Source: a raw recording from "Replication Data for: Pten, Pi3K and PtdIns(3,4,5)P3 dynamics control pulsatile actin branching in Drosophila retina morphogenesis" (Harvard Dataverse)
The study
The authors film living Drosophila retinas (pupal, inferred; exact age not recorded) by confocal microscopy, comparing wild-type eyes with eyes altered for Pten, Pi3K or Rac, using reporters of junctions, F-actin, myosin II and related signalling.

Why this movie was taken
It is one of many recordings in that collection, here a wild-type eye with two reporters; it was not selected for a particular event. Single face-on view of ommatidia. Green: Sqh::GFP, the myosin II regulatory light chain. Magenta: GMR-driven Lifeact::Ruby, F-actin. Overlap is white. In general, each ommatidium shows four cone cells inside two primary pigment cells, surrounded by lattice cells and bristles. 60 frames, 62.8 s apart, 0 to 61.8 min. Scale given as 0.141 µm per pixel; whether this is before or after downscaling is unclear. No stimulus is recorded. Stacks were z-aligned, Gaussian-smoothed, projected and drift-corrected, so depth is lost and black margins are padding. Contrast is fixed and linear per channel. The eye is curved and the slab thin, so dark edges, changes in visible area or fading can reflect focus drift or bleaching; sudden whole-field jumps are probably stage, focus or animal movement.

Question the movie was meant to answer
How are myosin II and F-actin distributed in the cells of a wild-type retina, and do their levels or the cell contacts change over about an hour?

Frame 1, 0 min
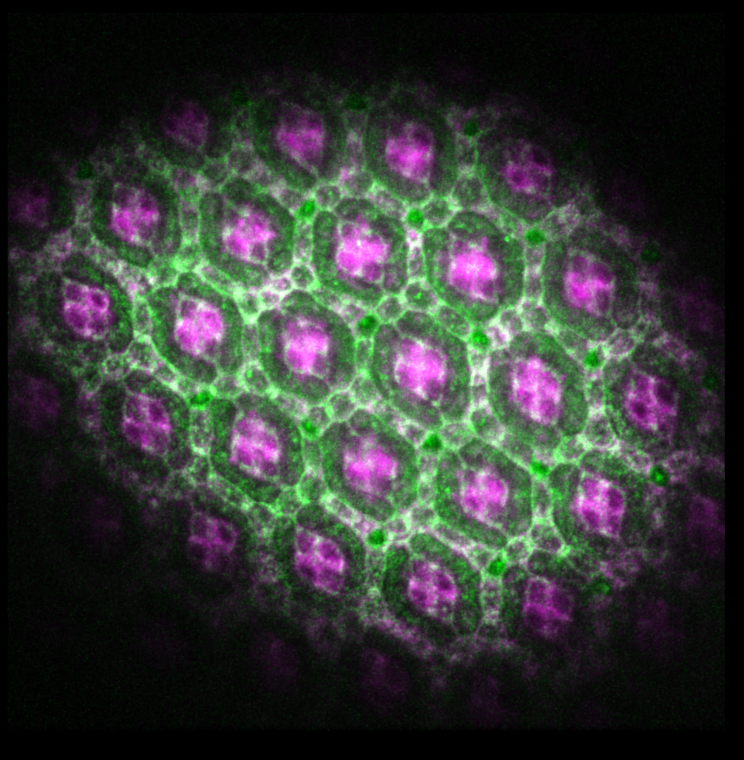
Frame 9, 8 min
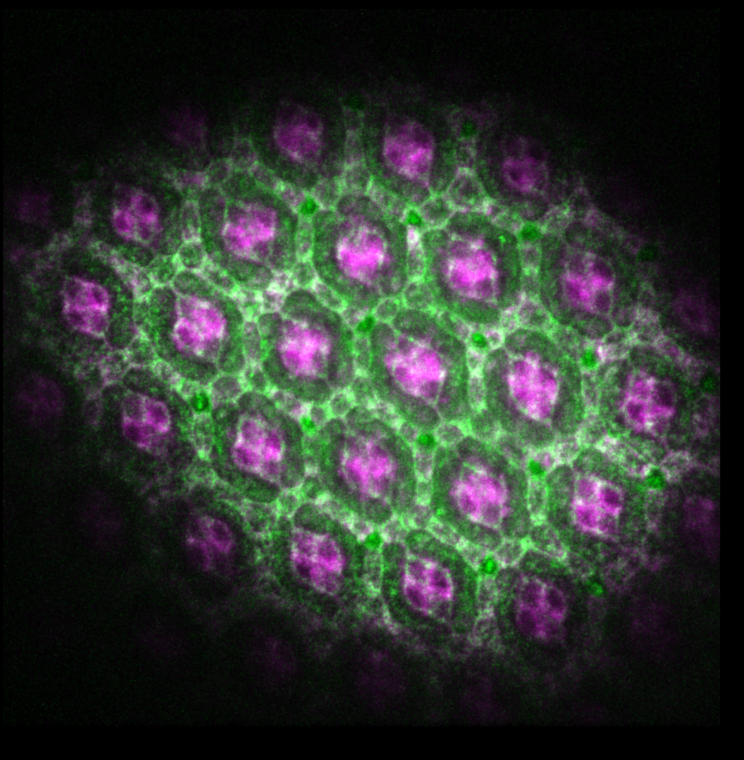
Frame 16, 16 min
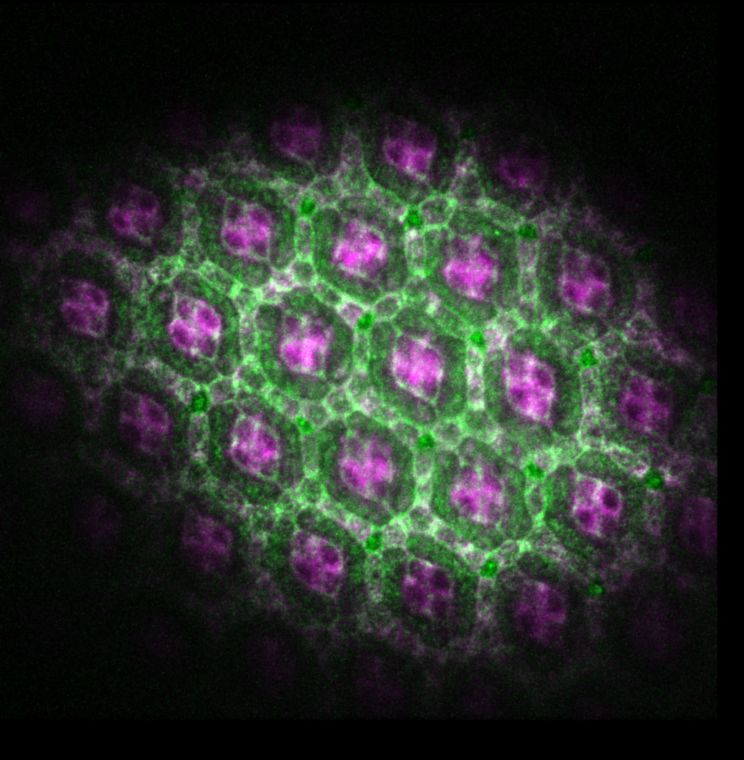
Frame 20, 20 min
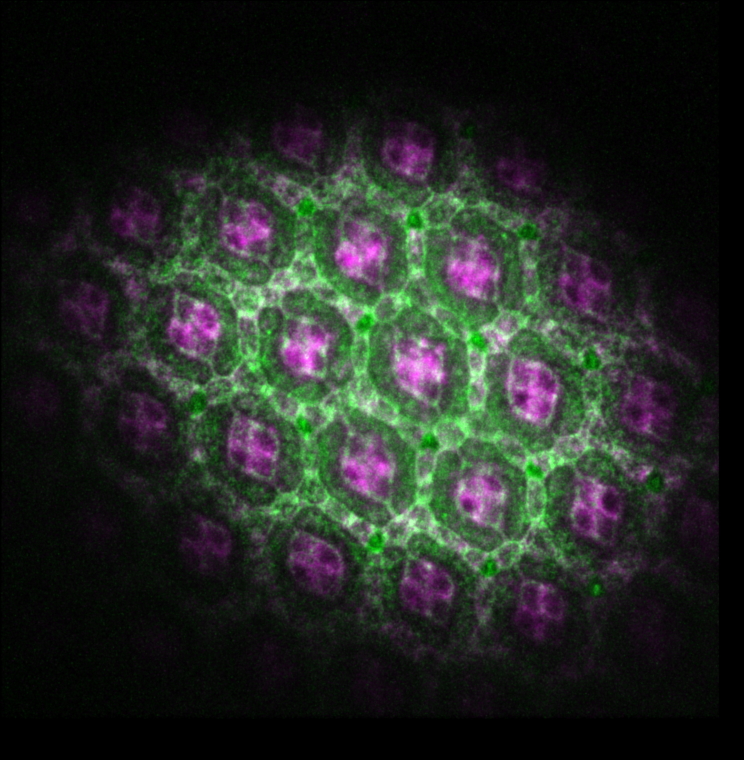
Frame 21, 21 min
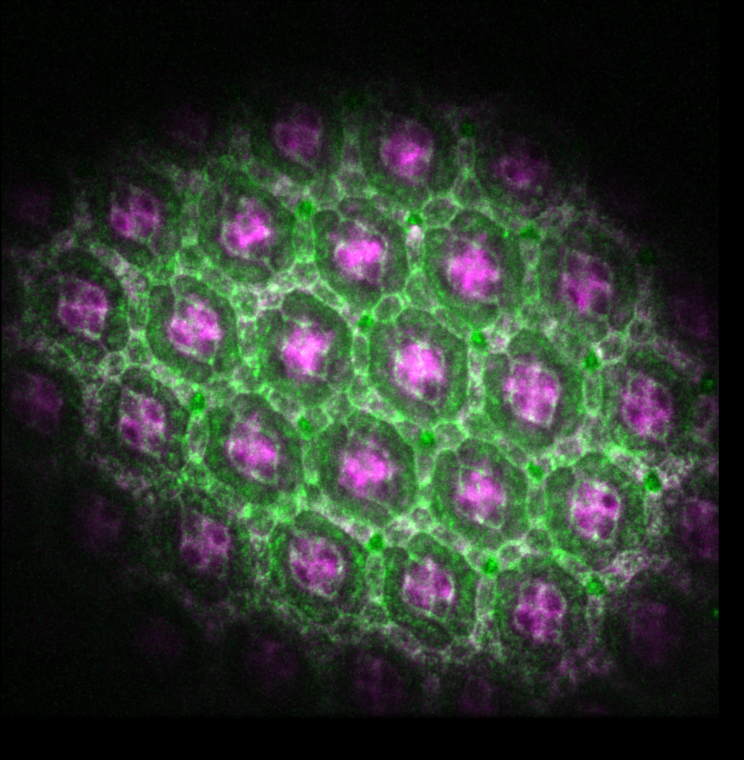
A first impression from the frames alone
A lattice cell gathers F-actin and myosin II, closes its apex over about fifteen minutes and lets a neighbour gain bristle contact. Seen: the cell is Lifeact-rich from the start, gains Sqh around 8-13 min, shrinks to a compact spot where both signals overlap, and is gone by about 25 min; the longer cell then meets the bristle and still does at 62 min. Known: surplus lattice cells are pruned by apoptosis at this stage. Inference: the cell's own actomyosin may drive its apical closure. It may be delaminating alive, or its neighbours may be squeezing it; because the spot is unresolved, its own medial myosin cannot be told from a ring in its neighbours. The order of events, with actin high before myosin rises and the apex shrinks, is the part worth measuring.

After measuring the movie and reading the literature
Actin-rich fly-eye cells shrink away beside bristles
In two living fly eyes, five small cells bright for an F-actin reporter were lost from the surface, each ending as a spot also bright for myosin while neighbours took the space; it looks like ordinary removal of surplus cells, and equally bright cells nearby survived.

The test that would settle cause is missing: no death marker, depth, volume control or mosaic myosin label, so who closes the apex, and whether the cell dies, is untested. What is seen is loss of small lattice cells from the apical surface: five cells in two wild-type eyes, three of them filmed from before shrinkage.

In the first reader's cell the junction with the longer neighbour moves from 27.5 to about 10 px from the bristle centre, mostly within 12 minutes, and the neighbour then abuts the bristle to frame 60. The neighbour mostly slides. Focus drift does not explain the loss: the cell stayed absent through refocusing at frames 21, 30 and 40. The first reset briefly recovered Lifeact below the closed apex, which hints at a deeper cell body (inference).

Two parts of the headline weaken. The cell does not gather F-actin: it starts Lifeact-bright and its integrated signal is flat, then falls. The myosin rise is small: about 10% at unchanged area, about 27% integrated, slightly above what packing predicts to frame 12 and below it from frame 16. Comparison spots fluctuate as much.

A fate count was added after review. Of the 28 strongest initial Lifeact spots, many of them vertices, five proved to be cells that were lost, each ending as a double-positive spot. A clear new one sits by a bristle in the second eye: bright to frame 22, a small Sqh ring at 22-26, a spot at 28-34, gone by 42, its place taken by the longer cell. But at least three equally bright bristle neighbours persist, and the search selected bright cells, so brightness cannot be called a predictor.

Order is only partly consistent. Lifeact is bright first in 3 of 3, by selection. A small Sqh rise precedes shrinkage in 2 of 3 and follows it in 1. A filled blob in one cell favours medial myosin; a ring in another favours junctional closure.

Projection, Gaussian smoothing and my 2-3 frame averaging can merge a ring into a blob, add overlapping layers and blur timing by a minute or two; they could produce much of the small Sqh rise and the apparent filling. They could not produce the 17 px junction shift or lasting neighbour contact. Fates were scored by eye, unblinded, from excerpts.

The nearest paper opened reports actin puncta before myosin puncta in delaminating amnioserosa cells; notum extrusion shows late actin and myosin, and retinal lattice pruning is known. What is left as new is a live two-reporter view in the retina, perhaps with an early F-actin-bright state. The source paper could not be read; its record does not mention this.

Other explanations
1. Focus drift hides an intact apex: about 5% for E1. FOR: signal fades in frames 1-20 and Lifeact partly returns at 21. AGAINST: the junction moved 17 px and the cell stayed absent through resets at 21, 30 and 40. E3 is weaker, its area later leaves focus. 
2. Myosin rise is packing, smoothing or noise: about 50%. FOR: net gain only about 27% in E1; comparison spots fluctuate as much; E3 rises only after shrinkage; after frame 14 packing more than accounts for E1. AGAINST: rises at constant area in E1 and E5, and E1 exceeds amount-conserved squeezing in frames 8-12. 
3. Neighbours squeeze the cell or close a purse-string: about 45%. FOR: the long cell slides bodily in E1; E5 shows a shrinking ring. AGAINST: E1's blob looks filled. 
4. Neighbour exchange or a pulse that re-expands: about 5%. AGAINST: no displaced or re-expanded bright cell seen in E1 or E5 to frames 60 and 50. E1's long-cell junction does drift back about 6 px late. 
5. Lifeact brightness is reporter expression or concentrated cytosol: about 45%. FOR: GMR-driven reporter, no volume marker, integral does not rise, bright cells persist.

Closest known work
Nearest: PMC12402285 (opened, selected passages). Delaminating amnioserosa cells; medioapical MyoII and actin stabilise as constriction begins, and subapical actin puncta precede myosin puncta. Same: actin before myosin in a leaving cell. Differs: embryonic tissue; puncta rather than a whole Lifeact-bright cell. 
PMC9233712 (opened, passages): pupal notum extrusion, about 30 min; neither MyoII nor F-actin clearly rises at onset, both accumulate in the last 10 min, dying cell slightly before neighbours. Same: late double-positive closure on a similar timescale. Differs: here Lifeact is bright before shrinkage. 
PMC7132776 (opened, passages): Sqh::GFP and LifeAct-Ruby co-localise in larval epidermal cells that constrict and delaminate. 
PMC1950886 (opened, passages): surplus interommatidial cells die by apoptosis in the pupal retina; no live actomyosin in passages read. 
PMC8180261 (abstract only): slow cone-cell intercalation, a different process. 
Left as new: a live two-reporter view of lattice-cell loss in the retina, not found in print by these searches; the source paper is unread.

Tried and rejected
Lifeact gathering: rejected, the integral does not rise (E1; E5 falls with area). Lifeact brightness as a sign of impending loss: not supported, bright cells persist. Filled-blob evidence for medial myosin: not reproduced in E5, which shows a ring. Spot search in Sqh-only movies: edge and drift artefacts. Angular-patch null: 103 detected 'bristles' included non-bristles, so not used. E3 segmentation after about frame 18 jumps to other structures, so only frames 1-17 used. Another bristle neighbour (second movie, x 446, y 629) is shrinking at frames 46-59 but is unfinished, so not counted. No repeated frames found; focus and brightness jumps at 21, 30 and 40 in the main movie; not checked in the second movie.

